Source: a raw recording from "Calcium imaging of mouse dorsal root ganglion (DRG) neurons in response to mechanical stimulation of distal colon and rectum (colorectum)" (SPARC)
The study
The authors keep ganglia connected to the colorectum ex vivo, apply mechanical and chemical stimuli to the gut, and ask which sensory neurons respond and in which DRG they lie.

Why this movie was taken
It is one of many recordings collected to survey ganglia and stimuli, not chosen for what it shows, and may be uneventful. It shows the S1 DRG of a male mouse (23.8 weeks, saline group). VGLUT2 sensory neurons express GCaMP6f (brighter when calcium rises); only a small share serve the colon. The stimulus, read from the file name, is probably graded colorectal distension (steps from 15 to 60 mmHg); onset times are not recorded. Top: widefield fluorescence, reduced in size. Bottom: same field, aligned, each spot's rise over its baseline relative to its surroundings (black none, white 5%), lightly smoothed. It hides field-wide changes; focus shifts, movement or debris can light it up, and rings or crescents are probably dust. 175 frames, 0 to about 35 s (timed from this mouse's other recordings), one in 12 kept, so brief events can be missed. Scale unknown.

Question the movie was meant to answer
Does calcium change in any neurons of this ganglion during the recording, and if so, where and when?

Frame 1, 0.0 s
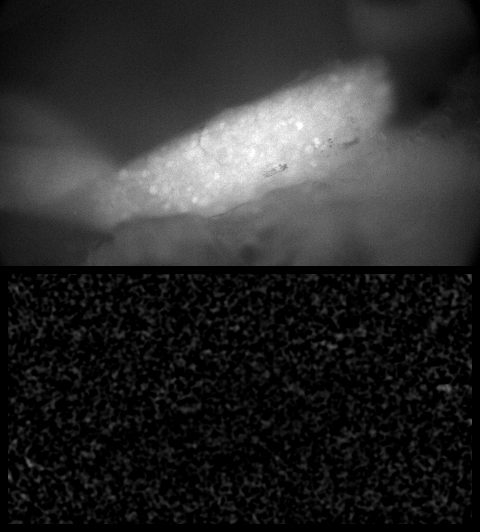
The S1 ganglion is an elongated sac of sensory cell bodies, held between paler, out-of-focus tissue that probably includes its nerve and root. Each neuron here is pseudounipolar: one axon branch runs to the periphery, for a few of them the colorectum, and the other to the spinal cord. When distension stretches the gut wall, mechanically gated channels in the endings should depolarise them. Spikes then travel past the ganglion and can invade the soma, where voltage-gated calcium channels open and GCaMP6f brightens. In a published preparation of this kind, the signal separates single spikes up to about 4 per second and fuses at 8 (PMC6513768). Pressure there rose through four 5-second steps, 15 to 60 mmHg, and low- and high-threshold afferents joined at different pressures; most lay in L6 and only about 8% in S1.

At the start, the ganglion appears quiet. Packed round somata glow at resting level, and a scattered few are brighter, which could reflect more indicator, higher resting calcium or better focus rather than firing. The relative-change map shows only weak mottling, with no soma-sized spot standing out within the ganglion. Faint patches at its upper edge and in the tissue beyond its far end are too weak or misplaced to call neuronal responses. Whether pressure has already been applied is unknown.

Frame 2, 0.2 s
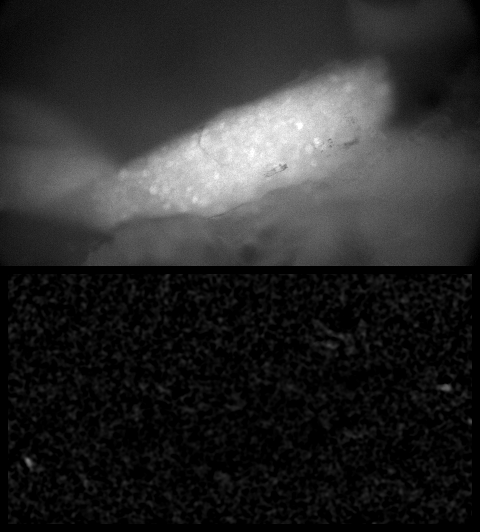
The ganglion's neurons still appear to be at rest: no soma-sized spot has risen above its neighbours, and the brighter cell bodies look as they did 0.2 s earlier. The fine mottling has reshuffled, as noise would, rather than building up in particular cells.

What has become slightly clearer is a set of faint streaks along the ganglion's upper margin near its far end, and small patches in the tissue beyond each end. The streaks are elongated and follow the edge, so slight movement or a focus shift of the ganglion against its darker surroundings is more likely than calcium entry into round somata. The end patches lie outside the packed cell bodies, so they are not evidence of a responding neuron either.

A strong burst of spikes could brighten GCaMP6f within this interval, but sparse firing might be lost in the noise. The quiet therefore does not tell us whether the gut is already being distended.

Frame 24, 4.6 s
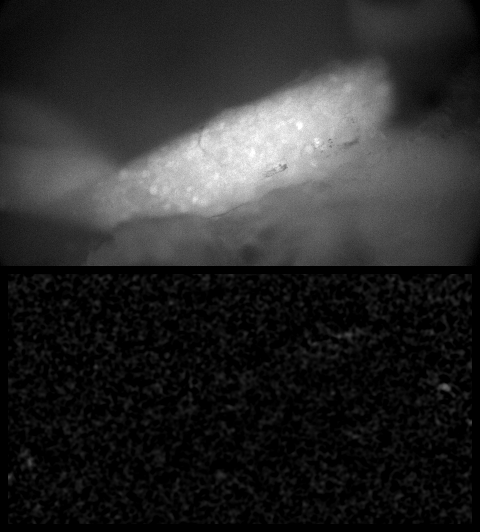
The ganglion's neurons stay quiet over these four seconds: no cell body brightens and then fades, and the scattered bright somata keep their resting glow. A sustained burst would probably have shown, since the fluorescence is sampled every 0.2 s and a cell rising by a few percent would stand clear of the noise, but a few isolated spikes or a response in a deep, blurred soma could still be missed.

The patches beyond each end stay in place throughout, and the streaks along the upper margin persist while changing shape. A single calcium transient should have decayed by now. Tonic firing could hold calcium up, but these signals lie outside the packed somata or follow the tissue edge, so slight movement, a focus offset or dust remains likelier.

The tissue as a whole holds still, so nothing yet hints at a stimulus reaching the gut. In other work, low-threshold afferents make up about a third of the few colorectal neurons in S1 and respond from the lowest pressure (PMC6513768). Their absence here could mean that pressure has not yet risen, or that none lies in focus.

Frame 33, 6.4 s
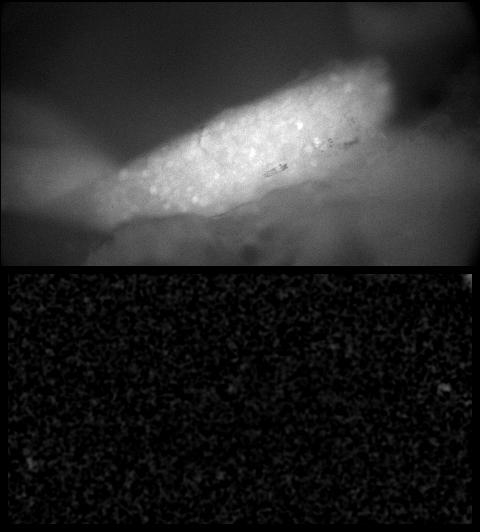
The ganglion's surroundings shift for the first time while its neurons show no convincing calcium response. Between about 5.6 and 6.0 s the blurred tissue around the ganglion moves to a new state and stays there, and the streaks along the upper margin fade, nearly vanishing by 6.4 s. Their joint loss along an edge fits this movement better than several neurons ending their firing together. A new glow at the field's extreme corner, well away from the ganglion, fits it too.

Distension could tug on the attached nerve. In this mouse's two shear-flow recordings the tissue jumps once and returns about 22 s later, as one long stimulus would make it do, so a jump may mark a stimulus starting. That is an inference, because no pressure record exists.

The scattered bright somata keep their resting glow. A faint spot just inside the upper margin, midway along the ganglion, is slightly above the mottling but too weak and too new to call a response. The patches beyond each end persist, unlike transients.

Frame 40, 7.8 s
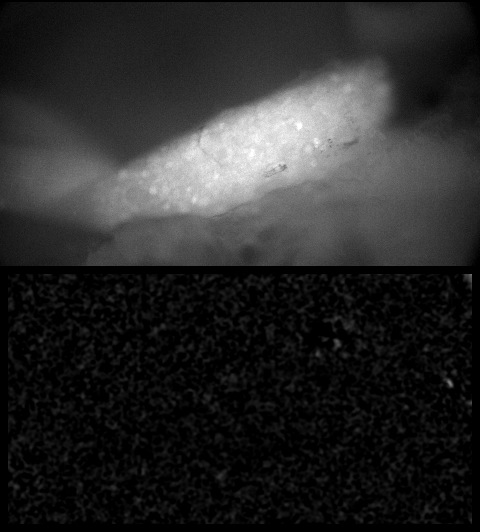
The ganglion has probably shifted slightly again, and no neuron gives a clear calcium response. Between 6.8 and 7.2 s several places change together: the patch beyond the far end narrows into a brighter sliver, the one beyond the near end fades, and a small cluster lights up across the upper margin near the far end, where the earlier streaks were. Separate neurons would hardly switch in step with tissue outside the cell bodies, and the cluster sits beside darkened gaps, as expected when bright cells or edges move.

One spot in the cluster deserves caution. It lies at or close to a bright soma just inside the margin and holds from 7.2 to 7.8 s, long enough for a GCaMP6f transient or sustained firing. A soma that fades while its surroundings stay put would favour calcium. A gut contraction or pressure step might tug the nerve, but that is a guess. The faint mid-ganglion spot has not grown, so it was probably noise.

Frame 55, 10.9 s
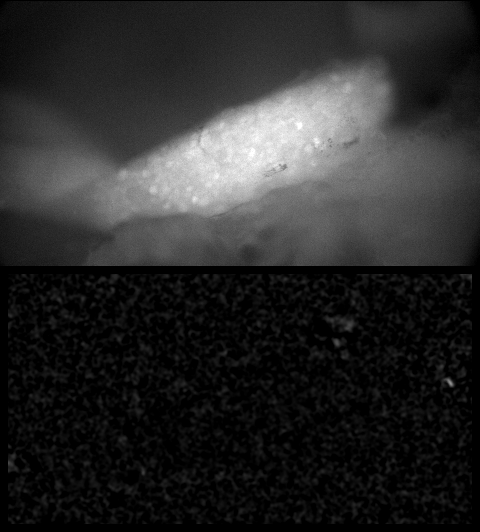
The ganglion still shows no clear calcium transient: no soma brightens sharply and then decays. The tissue holds its shifted position until about 10.1 s, then swings most of the way back by 10.9 s, roughly five seconds after it first moved. In published experiments of this kind each pressure step also lasts 5 s (PMC6513768), so a first step starting and ending is a plausible cause, though unproven.

The questionable signal at the bright soma inside the upper margin has lasted, with fluctuating strength, from 7.2 to 10.9 s. An isolated GCaMP6f transient would have faded by now, leaving tonic firing or displacement. Displacement is likelier because the adjoining marginal patches change shape with it, and the same spot rises with the tissue jump in one of this mouse's shear-flow recordings.

A tiny, weak spot among the near-end neurons recurs in one place, which fits a fixed edge or a slight offset better than a burst. At 10.9 s a faint rise also appears at a bright soma on the near-end margin, too weak to call a response. If pressure was raised, the neurons in focus stayed below detection at this level.

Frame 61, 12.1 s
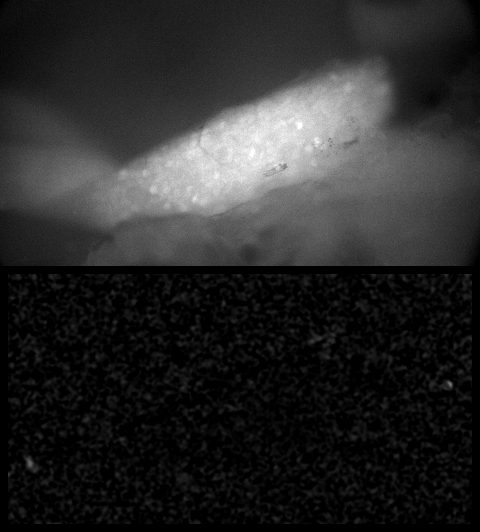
The ganglion completes its slip back towards an earlier position, and no neuron shows a convincing calcium transient. The questionable signal at the bright soma inside the upper margin holds until about 11.5 s and is nearly gone by 11.7 s. Loss within a few tenths of a second could suit GCaMP6f after firing stops, but the surroundings change with it: the neighbouring marginal patches fade, faint edge-following streaks return by 11.9 s, and a patch beyond the near end reappears. This resembles the pattern before 6 s, so a reversible displacement explains the soma's apparent rise better than sustained firing in that cell.

The weak rise at the near-end margin has also faded into the mottling without strengthening, so it gains no support as a response. The outward shift and return, about five seconds apart, suit a pressure step applied and released better than gut contraction, because in the published version of this preparation nifedipine in the bath suppresses contractions (PMC6513768). If so, that step recruited no visible colonic afferent.

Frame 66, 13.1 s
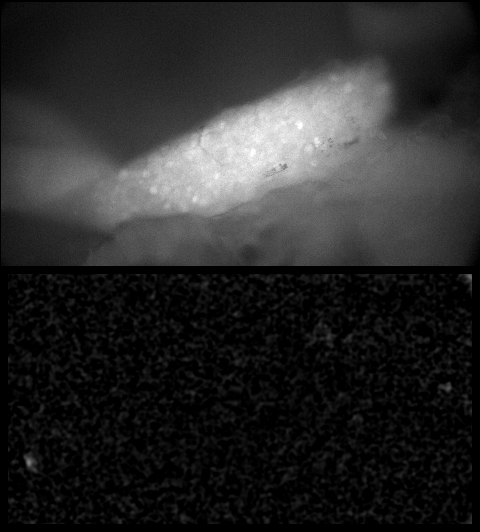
The ganglion's neurons remain at rest: over this second no soma brightens and decays, and the bright cell bodies keep their steady glow. The bright soma inside the upper margin, whose apparent rise ended near 11.7 s, does not light up again, so nothing suggests that it is firing repeatedly.

The tissue instead begins a second shift. From about 12.3 s the blurred surroundings drift in the same direction as near 6 s; the patch beyond the near end broadens and brightens while the one beyond the far end weakens, and a glow returns at the field's extreme corner. Such opposed changes in tissue outside the packed somata fit displacement better than calcium entry. The faint patches across the upper margin near the far end also change shape without settling on one cell body.

The second start comes about six and a half seconds after the first. A staircase of pressure steps with short gaps would produce this spacing, and if so this is probably the second, higher step. Slow bath flow could also do it.

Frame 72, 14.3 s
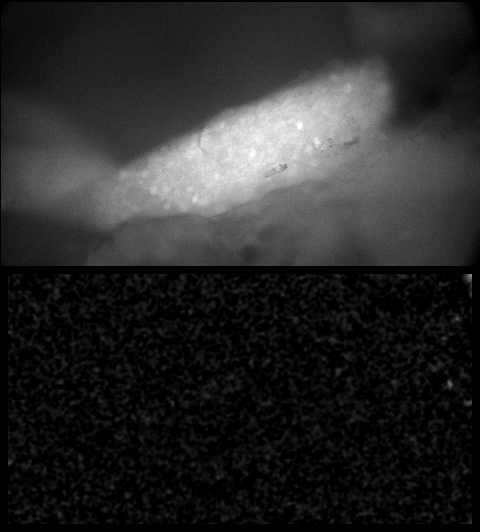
The ganglion keeps moving into its second shift, while its neurons stay below detection. The surrounding tissue drifts steadily further until 14.3 s, the patch beyond the near end shrinks from about 13.5 s and is gone by 14.3 s, and a short streak at the upper margin near the far end strengthens from about 13.3 s, then fades to nothing.

That rise and fall over roughly a second would suit a GCaMP6f transient, but the streak is elongated, lies along the edge and fades alongside tissue that holds no packed somata, so displacement remains likelier. The corner glow and a small sliver beyond the far end persist, much as they did around 7 s. The bright soma inside the margin has not lit up, so the movement is not an exact repeat.

A faint haze near the middle of the upper margin at 14.1–14.3 s barely exceeds the mottling, and no cell body there brightens. If the shift marks a second pressure step, the visible afferents have not answered its first two seconds. Two shifts are too few to establish a rhythm.

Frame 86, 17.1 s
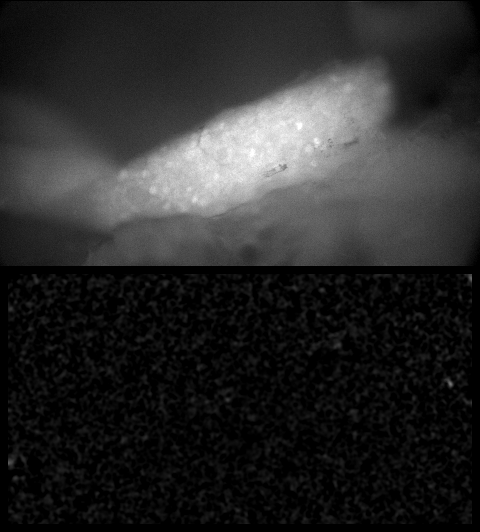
Two neurons now probably fire briefly, the first convincing calcium transients so far. Inside the upper margin, midway along the ganglion, a small round spot appears at 15.3 s, peaks at 15.9 s about 5% above its surroundings, halves within about half a second and is nearly gone at 17.1 s. A second, near the lower margin, jumps from nothing to almost 5% between 15.5 and 15.7 s and fades by 16.5 s. A steep rise followed by a smooth decay in one place is what GCaMP6f does after a few spikes.

The tissue is steady while both spots rise and fall, and neither site lights up during the earlier shifts, so displacement and the edges of nearby dark deposits explain them poorly. Both are only about half as wide as a large soma, so they may be small neurons or cells partly in focus; passing debris in two places at once is unlikely but not excluded.

Both fire some three seconds into the second shift, and the tissue snaps back only at about 17.0 s. If that shift is a pressure step, they responded late and briefly within it; chance spontaneous firing is the alternative. The bright soma inside the upper margin also lights up from 14.7 to 15.3 s, again with neighbouring patches, which suggests displacement.

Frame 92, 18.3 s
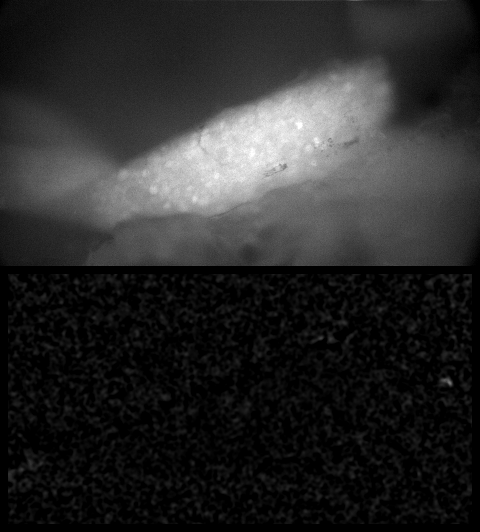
The neuron inside the upper margin, midway along the ganglion, has returned to rest: the last trace of its spot is lost in the mottling from 17.3 s and does not come back. It fired in one short episode, and the second cell near the lower margin also stays silent. Both had faded before or as the tissue returned, so their bursts ended on their own rather than being cut off by the movement. A neuron following a held distension might be expected to keep firing, so a link to pressure remains possible but unproven.

The tissue completes its return by about 17.5 s and then holds nearly still, ending a second shift that lasted almost five seconds, like the first. As it settles, the patch beyond the near end fades, a fainter one appears closer to the ganglion, and the marginal patches near the far end turn from an arc into thin streaks. Calcium in a fixed soma should dim in place, not change outline, so these reflect movement or refocusing. No other neuron shows a convincing rise.

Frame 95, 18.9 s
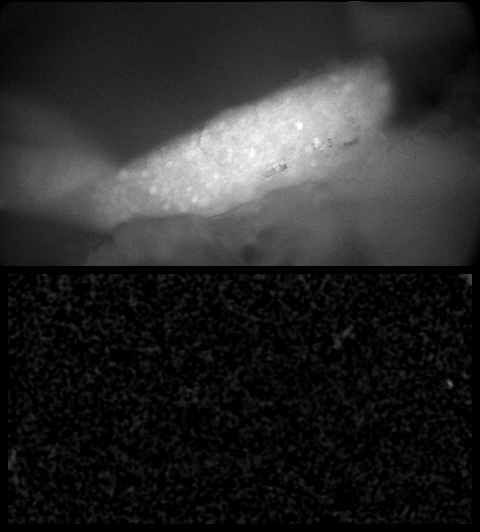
The tissue jumps into a third shift while the ganglion's neurons remain at rest. Between about 18.5 and 18.9 s the surroundings move abruptly in the same direction as before. The streaks along the upper margin near the far end give way to a short slanting patch across the same edge, the patch beyond the near end disappears, the one beyond the far end shrinks to a small spot, and the glow at the field's corner returns. Calcium entering fixed somata should not redraw these outlines together.

The shifts have now begun near 6, 12.4 and 18.6 s, and the first two each lasted close to five seconds. That regular spacing fits a staircase of 5-second pressure steps, the protocol used in a published preparation of this kind (PMC6513768), much better than bath drift. Pressure itself is not recorded, so this is an inference. If the steps rise in order, this would be the third, high enough to be noxious, and high-threshold afferents should now be recruited.

The two neurons that fired briefly near 16 s show no second transient.

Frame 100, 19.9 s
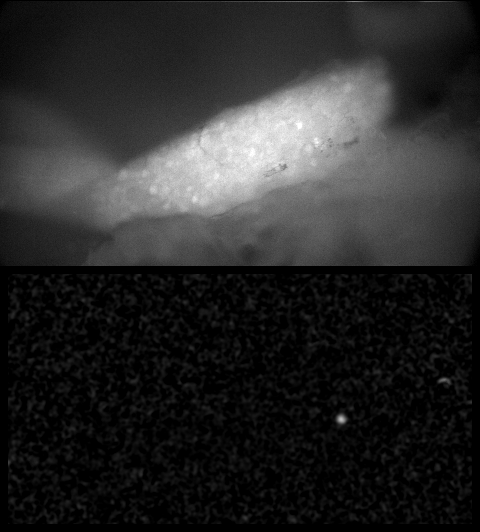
A neuron at the ganglion's lower margin toward the far end is very probably firing. A round, soma-sized spot is at the noise level at 19.1 s, faint at 19.3 s, and climbs in one place to its brightest at 19.9 s, when the soma itself is about 6% brighter. Calcium entering with each spike of a continuing train would build up like this, because GCaMP6f decays too slowly to reset between closely spaced spikes. A single spike should have peaked sooner.

The rise starts about half a second after the third tissue shift, which suits an afferent recruited as pressure is stepped up. Displacement alone explains it poorly: once the jump at 18.6 s is over the tissue changes little, while the soma keeps brightening. Nor is it a particle from the dark deposits nearby, because the same site also brightens in this mouse's other three S1 recordings. In the other distension recording it is likewise strongest from the third of four tissue shifts.

The neuron barely responded, if at all, to the first two shifts, so a high pressure threshold is likely. The timing is inferred from tissue movement, not measured.

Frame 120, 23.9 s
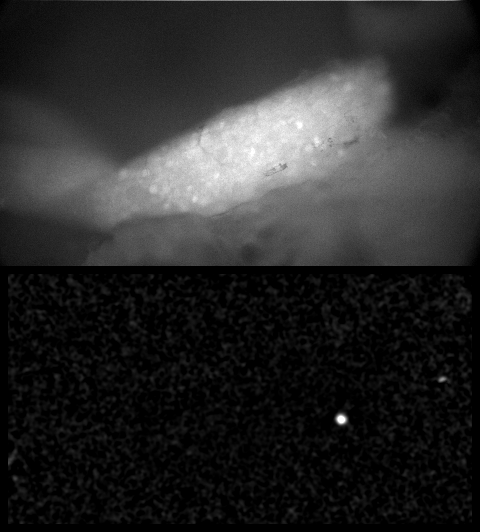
The neuron at the lower margin, toward the far end, is now very probably in sustained firing. Its round, soma-sized signal reaches the map's 5% ceiling by 20.5 s and stays there, fixed in place, through 23.9 s. The soma's own fluorescence, which is not clipped, keeps climbing: about 13% above rest at 20.9 s and near 15.5% from 22.7 to 23.5 s, before easing slightly. Calcium therefore builds quickly and then levels off, as when spikes keep entry roughly in balance with clearance; a single brief burst would have faded well within these four seconds.

The tissue stays in its third shift throughout and starts back only at about 23.6 s, and other bright somata hold steady to within a fraction of a percent, so neither movement nor focus produces this rise. The response lasts about as long as the shift, which suits a slowly adapting colonic afferent held under one pressure step. Spontaneous firing is less likely but not excluded without a pressure record. No other soma joins in, so this is one cell's activity rather than a ganglion-wide response.

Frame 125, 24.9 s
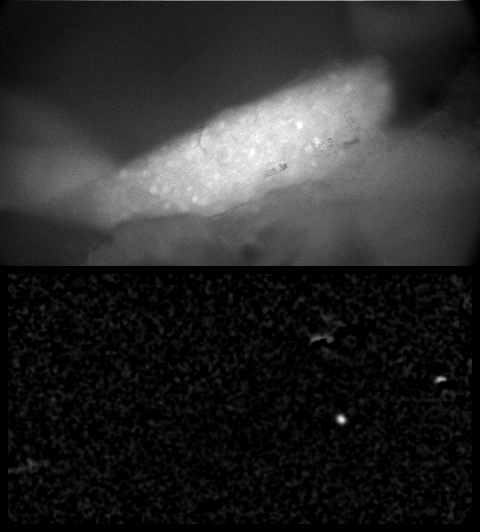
The neuron at the lower margin is now clearing calcium, because its firing has probably slowed or stopped. The soma falls from about 14% above rest at 23.9 s to under 8% at 24.9 s, dimming in place. Pumps in the plasma membrane and endoplasmic reticulum, with mitochondrial uptake, normally remove such a load; a half-time of little over a second fits a large load or some continuing spikes.

The dimming begins just after the tissue swings back at about 23.6 s, some five seconds after the third shift began. Release of a pressure step would explain both: the nerve slackens, the wall is no longer stretched and the afferent falls silent. Streaks along the upper margin from 24.3 s, a stronger sliver beyond the far end and a near-end patch by 24.5 s belong to the same return.

Defocus can explain little of the dimming, because other bright somata lose only about 2% of their contrast while this one loses about half its signal. Adaptation to a held stimulus is still possible, but the coincidence with the return favours release. No other soma responds.

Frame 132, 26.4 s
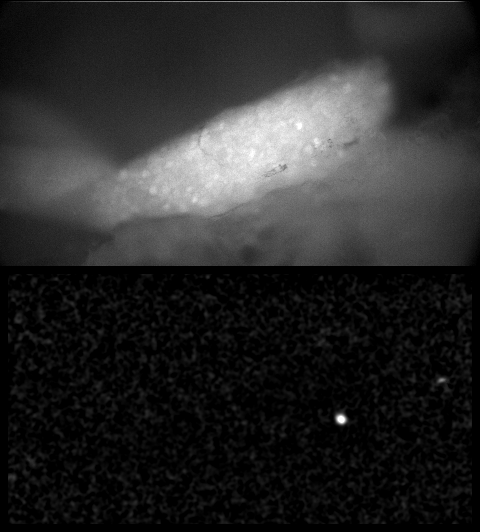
The neuron at the lower margin has very probably fired again before clearing its earlier calcium load. It is weakest at 25.1 s, about 6% above rest, climbs in place from 25.3 s to about 15% by 26.0 s and eases to 12% by 26.4 s. Renewed spikes would reopen voltage-gated channels and add calcium faster than pumps remove it, and a rise over half a second or so fits GCaMP6f.

The recovery starts as the tissue makes a fourth jump, centred near 25.3 s and about 6.7 s after the third. A new pressure step, stretching the gut wall again after a pause of under two seconds, would explain the pair. The other distension recording of this ganglion shows the same sequence in the same cell: a trough between the third and fourth shifts, then a second rise within half a second of the fourth.

A return to focus is not enough, because neighbouring bright somata scarcely change while this one more than doubles its signal. Its second peak is no higher than its first, although in an ascending staircase the pressure would be greater; indicator near its range limit, adaptation or a ceiling on firing could account for that. No other soma joins in.

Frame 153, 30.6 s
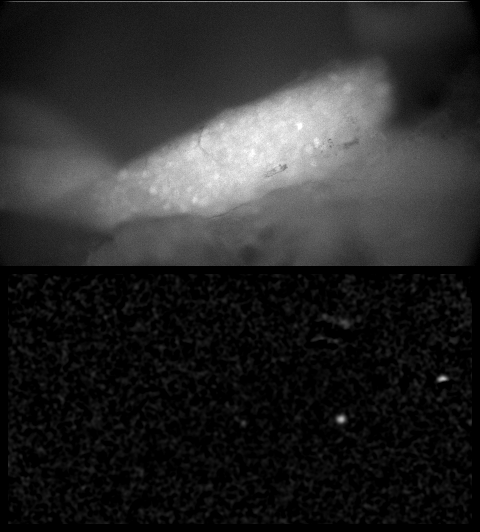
The neuron at the lower margin is probably slowing its firing and clearing calcium again. Its soma fluctuates between about 10 and 14% above rest until 28.0 s, falls to 6% by 29.6 s, recovers to nearly 9% at 29.8 s and is down to 5.5% at 30.6 s. Such an uneven decline fits uptake and extrusion gaining on calcium entry while occasional spikes add more. Most of the fall comes while the tissue still holds its fourth shift and no streaks mark the upper margin, so the afferent seems to adapt under a held stimulus. The tissue starts back only at about 30 s, when release may complete the decline.

A second neuron, small and in the ganglion's interior toward the near end from the first cell, fires. Its spot rises to about 4% between 29.4 and 29.8 s and decays by 30.4 s, the steep rise and smooth fall of one or a few spikes. The same spot gives similar transients in both of this mouse's shear-flow recordings, once before that stimulus appears to begin, so it is a neuron rather than debris and is probably spontaneously active. A third soma, inside the upper margin, rises only about 2% at 29.6 s, too little to be sure of.

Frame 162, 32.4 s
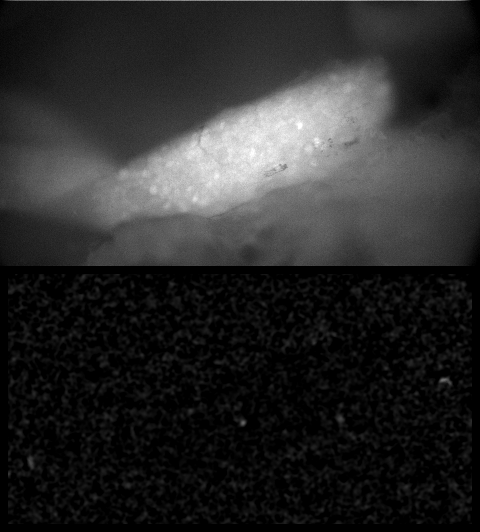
The neuron at the lower margin is probably clearing its remaining calcium now that its firing has nearly or fully stopped. Its soma dims steadily in place from 5.5% above rest at 30.6 s to just over 2% at 32.4 s, halving in roughly 1.3 s, as it did after the third shift. The tissue has returned almost to its starting position by 31.4 s, ending the fourth shift, so the afferent falls quiet as the probable last pressure step is released. The upper-margin streaks vanish between 31.8 and 32.2 s, yet the soma keeps fading, so displacement does not drive the decline.

The small interior neuron fires again, with separate transients peaking near 31.0 and 32.2–32.4 s. The first coincides with a small lurch of the tissue that lights several places at once, so its size is uncertain; the second comes while the tissue is still. Spaced about 1.2 s apart since 29.8 s, they suggest slow, fairly regular firing of one or a few spikes at a time. It carries on after the tissue has settled, so it does not look tied to pressure. The bright soma inside the upper margin also rises weakly at 31.0–31.4 s alongside the near-end patch, which again suggests movement.

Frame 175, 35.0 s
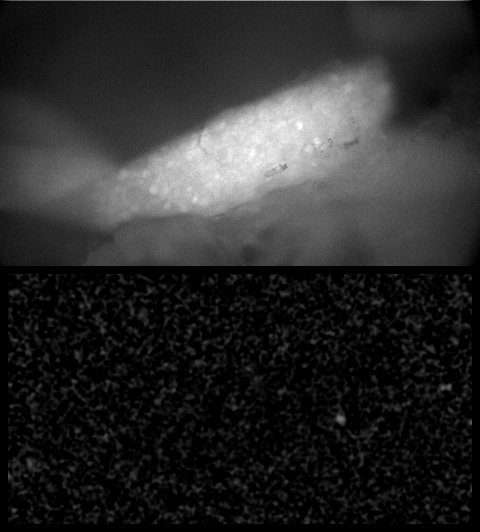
The neuron at the lower margin finishes most of its calcium clearance and then probably fires weakly again. Its signal sinks into the mottling by 33.2 s, jumps in place by 33.6 s to about 4% above rest, decays through 34.6 s and is near 4% again at 35.0 s, far below its earlier peak. Abrupt rises with partial decay suit single spikes or brief groups of them. They come after the tissue has settled from its fourth shift, so they look like after-discharge or spontaneous firing rather than a new response. A patch across the upper margin at 33.8–34.2 s follows the first rise and can hardly cause it; the second comes as the whole map grows noisier.

The small interior neuron fires twice more, near 33.6 and 34.4 s, each time rising by 2–3% and fading over several tenths of a second. Together with its earlier transients this makes five in under five seconds, about one per second, a slow train that begins late and outlasts the stimulus.

The recording thus ends with one neuron whose main response began at 19.3 s, half a second after a tissue shift that probably marks a pressure step, and a second that fires slowly on its own.

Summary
VGLUT2 sensory neurons in the S1 ganglion carry signals from the periphery, including the colorectum, to the spinal cord. When spikes invade a soma, voltage-gated channels admit calcium and GCaMP6f brightens until pumps and uptake clear the load. The tissue around the ganglion shifts and returns four times, at about 5.7–10.6, 12.4–17.0, 18.6–23.6 and 25.3–30 s. This probably marks four pressure steps of about five seconds, the staircase used in a published preparation of this kind (PMC6513768). The first shift brings no visible response. Near 16 s, during the second, two small neurons each give one brief transient.

One neuron at the lower margin, toward the far end, then fires strongly. Its signal appears at 19.3 s, half a second after the third shift, and levels off near 15% above rest at 22.7–23.5 s. It falls to 6% at 25.1 s as the tissue returns, rises to 15% by 26.0 s with the fourth shift, declines unevenly from about 28 s and sinks into the mottling by 33.2 s. Weak rises follow at 33.6 and 35.0 s. A small interior neuron fires about once a second from 29.8 s.

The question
Yes: calcium very probably changed in at least four neurons. The clearest is the lower-margin cell, from 19.3 s to the end with pauses. The quiet site at 17.1 s, the fixed signal at 24.9 s and the weaker return at 35.0 s show this, as do the rise at 19.3–20.5 s and the decay at 30.6–33.2 s. Two brief transients come at 15.3–17 s, midway along the upper margin, and at 15.7–16.5 s near the lower margin; the interior cell gives five between 29.8 and 34.4 s. The upper-margin and end patches are movement. The lower-margin cell's timing, and its matching response in this mouse's other distension recording, make a distension response likely. Without a pressure record this remains an inference, and deep, very brief or field-wide responses could be missed.

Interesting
1. The lower-margin neuron responds to the third and fourth shifts but not visibly to the first two. A high-threshold afferent would do this, a class that made up 45% of S1 colorectal afferents in other work (PMC6513768). I am moderately confident of the link to distension, less of the class, because in the other distension recording the cell rises weakly in the first two steps, and it is weakly active under shear. Synchronised pressure with randomised steps, then lidocaine on the nerve, would test it.

2. No adjoining soma visibly joins in during more than ten seconds of activity. In mice with colonic inflammation, gap-junction coupling between satellite glia rises strongly and neuron–neuron coupling also increases (PMC4602093), so its absence may suit a saline-group ganglion. Confidence is low from one cell; comparing neighbours across treated mice, with gap-junction blockers, would test it.

3. The small interior neuron fires slowly after the last shift, and in one shear-flow recording fires before that stimulus appears to begin. It is probably spontaneously active, perhaps serving another target or driven from a cut axon; this is a guess. Long recordings without stimulus, then cutting the nerve and root in turn, would show where its spikes arise.

